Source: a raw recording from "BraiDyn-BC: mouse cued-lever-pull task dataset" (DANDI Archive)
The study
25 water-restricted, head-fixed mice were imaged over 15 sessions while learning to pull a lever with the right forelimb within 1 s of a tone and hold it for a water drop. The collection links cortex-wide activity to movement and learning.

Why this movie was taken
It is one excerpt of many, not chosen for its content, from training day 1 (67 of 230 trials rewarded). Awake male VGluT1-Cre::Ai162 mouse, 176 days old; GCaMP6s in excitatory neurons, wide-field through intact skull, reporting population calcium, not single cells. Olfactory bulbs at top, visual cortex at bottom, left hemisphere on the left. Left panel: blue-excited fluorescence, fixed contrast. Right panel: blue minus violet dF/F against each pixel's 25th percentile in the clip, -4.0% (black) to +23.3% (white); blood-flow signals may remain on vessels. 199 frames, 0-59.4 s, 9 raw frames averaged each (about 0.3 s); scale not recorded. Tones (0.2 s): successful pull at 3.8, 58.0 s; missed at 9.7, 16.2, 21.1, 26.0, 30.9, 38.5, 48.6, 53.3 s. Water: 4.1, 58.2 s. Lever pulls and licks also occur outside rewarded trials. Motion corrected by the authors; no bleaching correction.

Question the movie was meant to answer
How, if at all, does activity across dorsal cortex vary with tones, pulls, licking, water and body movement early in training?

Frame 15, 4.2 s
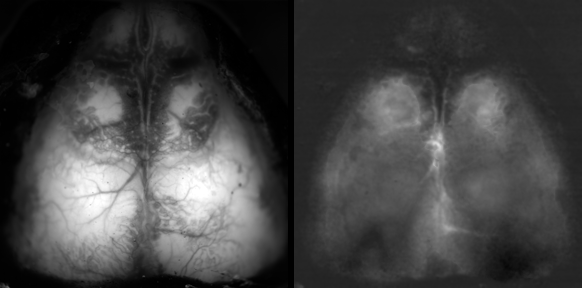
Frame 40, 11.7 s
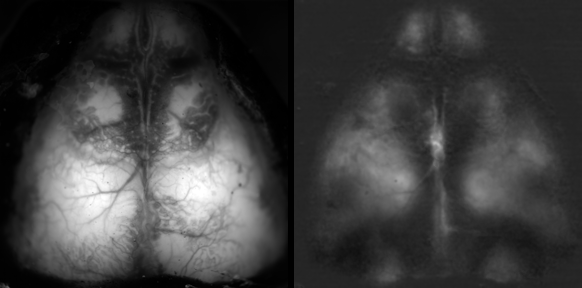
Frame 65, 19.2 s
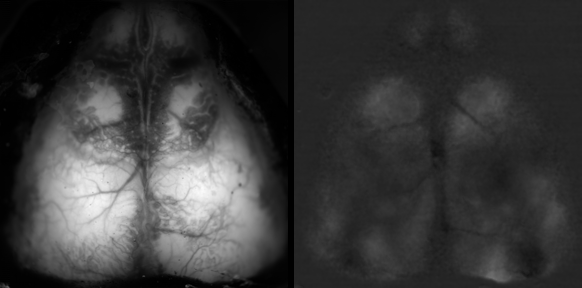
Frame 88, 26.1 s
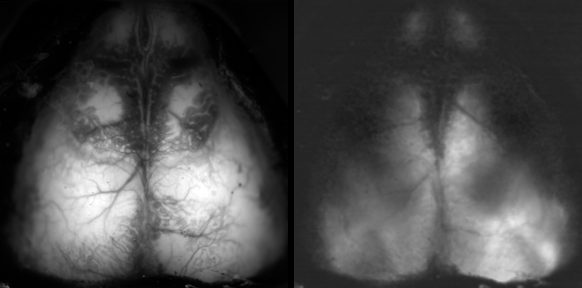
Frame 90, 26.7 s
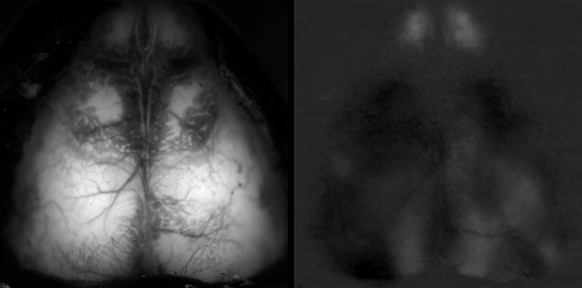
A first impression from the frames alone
Tones answered by licking or a pull mostly arrive when the olfactory bulbs are quiet. In the frames the bulbs are below baseline shortly before or around four answered tones (3.3 s before 3.8; 9.9 s, just after 9.7; 15.0-15.6 s before 16.2; 57.6 s before 58.0), and they are at or slightly below baseline at 52.5 s before 53.3. Around most unanswered tones the bulbs are raised or at baseline (20.1 s before 21.1; 26.1 s at 26.0; 30.3 s before 30.9; about 38.7 s at 38.5). The 48.6 s tone is ambiguous, because the bulbs are falling from 47.4 to 49.2 s. Low bulb signal probably marks slow breathing and stillness. Inference: bulb state may report, before the sound, whether the animal is ready to act. Ten tones is few, and the pattern was noticed afterwards. Self-initiated actions are mixed: the bulbs are low before the 33.2 s licks but raised before the 27.8 s licks and 44.7 s pull. The notes describe only the bulbs' lag after somatosensory activity.

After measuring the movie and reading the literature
Quiet smell centre before answered tones: one clip
In one minute of recording, a mouse's olfactory bulbs were dimmer just before all five tones it answered than before all five it ignored, but none of four other recordings that could test this showed the same split, and most of it shrinks once the time since the mouse last moved its tongue or the lever is allowed for.

The test the claim most needs came out against it: in none of four other movies with both kinds of tone does the bulb signal separate them, and across those movies it is lower before the answered tone in 32 of 66 pairs. Two further tests, the session's full 230 tones and a record of breathing, cannot be run here.

What is seen is clear. The two olfactory bulbs wax and wane together over seconds. In this one-minute clip their level before all five answered tones (-3.0% to +0.2%) was below that before all five ignored tones (+1.3% to +3.2%). This holds in each bulb, with every mask, in blue light without blood-flow correction, and without the first tone, around which the excerpt may have been cut. Averaging and the fixed baseline cannot reorder tones, but averaging does hide single breaths.

The pattern was noticed afterwards, in ten tones and one of many regions. Shifting the slow trace along the clip gives a perfect split in the same direction in 1% of shifts and a strong split either way in 8%.

Much of it may be the wake of earlier movement. In all six movies the bulbs are dimmer more than three seconds after a lick or pull than within two seconds of one. Three of five ignored tones here came 0.5-2.7 s after licking; no answered tone did. The task adds to this, since a pull between trials postpones the next tone by 3-4 s. With time since last action regressed out, separation in this clip falls from 1.0 to 0.68 (p = 0.42), or 0.80 with load-sensor movement added (p = 0.15).

Some results go the other way. Matching tones to tone-free moments of similar recency leaves a dip before answered tones here (p = 0.007) and a weak one elsewhere (p = 0.09). Two ignored tones came after pauses of 3.8 and 6.2 s. One other mouse leans the same way after adjustment (0.88, p = 0.056), while the same mouse on two later days leans the opposite way (10 of 32 pairs). With 13 ignored tones elsewhere, a moderate effect is not excluded.

That a dim bulb goes with time since action is shown; its link to the load sensor is clear in four of six movies. That it marks slow breathing or readiness is untested. The nearest result I opened is a small fall in baseline cortical fluorescence before choice trials; only the bulb would be new, and that did not repeat.

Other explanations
1. A breathing or arousal state, seen as a quiet bulb, favours answering (about 15%). For: split in 5 of 5 v 5 of 5 here; recency-matched dip here (p = 0.007) and, non-significantly, in the other movies (z -0.86 against -0.67, p = 0.09; all movies pooled p = 0.034); other5 adjusted AUC 0.88, p = 0.056. Against: main clip after regression p = 0.42; four others after recency and movement adjustment 36 of 66 pairs, 0.55, p = 0.75; unanswered tones elsewhere are also slightly below matched times (-0.73 against -0.60, p = 0.31); 37 self-initiated action onsets in six movies start at the matched level (z -0.53 against -0.53), though the six in the main clip lie below it (-0.45 against -0.19) and the two in other5 above it. Untested: respiration and pupil are not in the movies.
2. Blood-flow correction, clipping or mask choice (under 3%). Against: blue-only light, both bulbs, all thresholds.
3. Response leaking into the pre-tone window (under 2%). Against: only frames ending before the tone were used.

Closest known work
PMC7758730 (opened by keyword), the nearest: mouse wide-field cortex; less 3-6 Hz power and a small but significant decrease in mean baseline fluorescence before choice than before miss trials. Same: lower pre-stimulus mean before answered trials. Differs: cortex, enforced stillness, many sessions; the passages returned give no bulb result. What would be left as new is the bulb, and that did not repeat.
PMC9671502 (opened by keyword): body movement falls and cortex changes for seconds before self-initiated lever pulls. Uncued; no bulb passage returned.
PMC11016285 (opened by keyword): pre-stimulus pupil and uninstructed movement relate to task state in an inverted U. No bulb.
PMC3610170, PMC7378796, opened by keyword: awake bulb activity follows sniffing. No link to answering a sound in the passages returned.
PMC12307678 (opened): bulb trace resembles pupil dilation around pulls.
Searches found no direct report in titles and abstracts.

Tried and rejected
Blue-only trace, each bulb, five masks, windows of 0.3-1.2 s, dropping the first tone: the main-clip split survives all, AUC 0.92-1.0. Pull-only labels: AUC 1.0 here from two pulls; 0.11-0.39 in the four others at 0.3-0.6 s. A 'below 30th percentile' rule: 10 of 10 right here; in the four testable others 13 of 22 low-bulb tones and 6 of 10 high-bulb tones were answered, the same proportion. Adding the four others to the main clip gives 57 of 91 pairs, p about 0.05-0.07, all of the excess coming from the main clip. The right bulb of other5 was too dim for the mask. Not available: the session's 230 tones, face video, respiration.

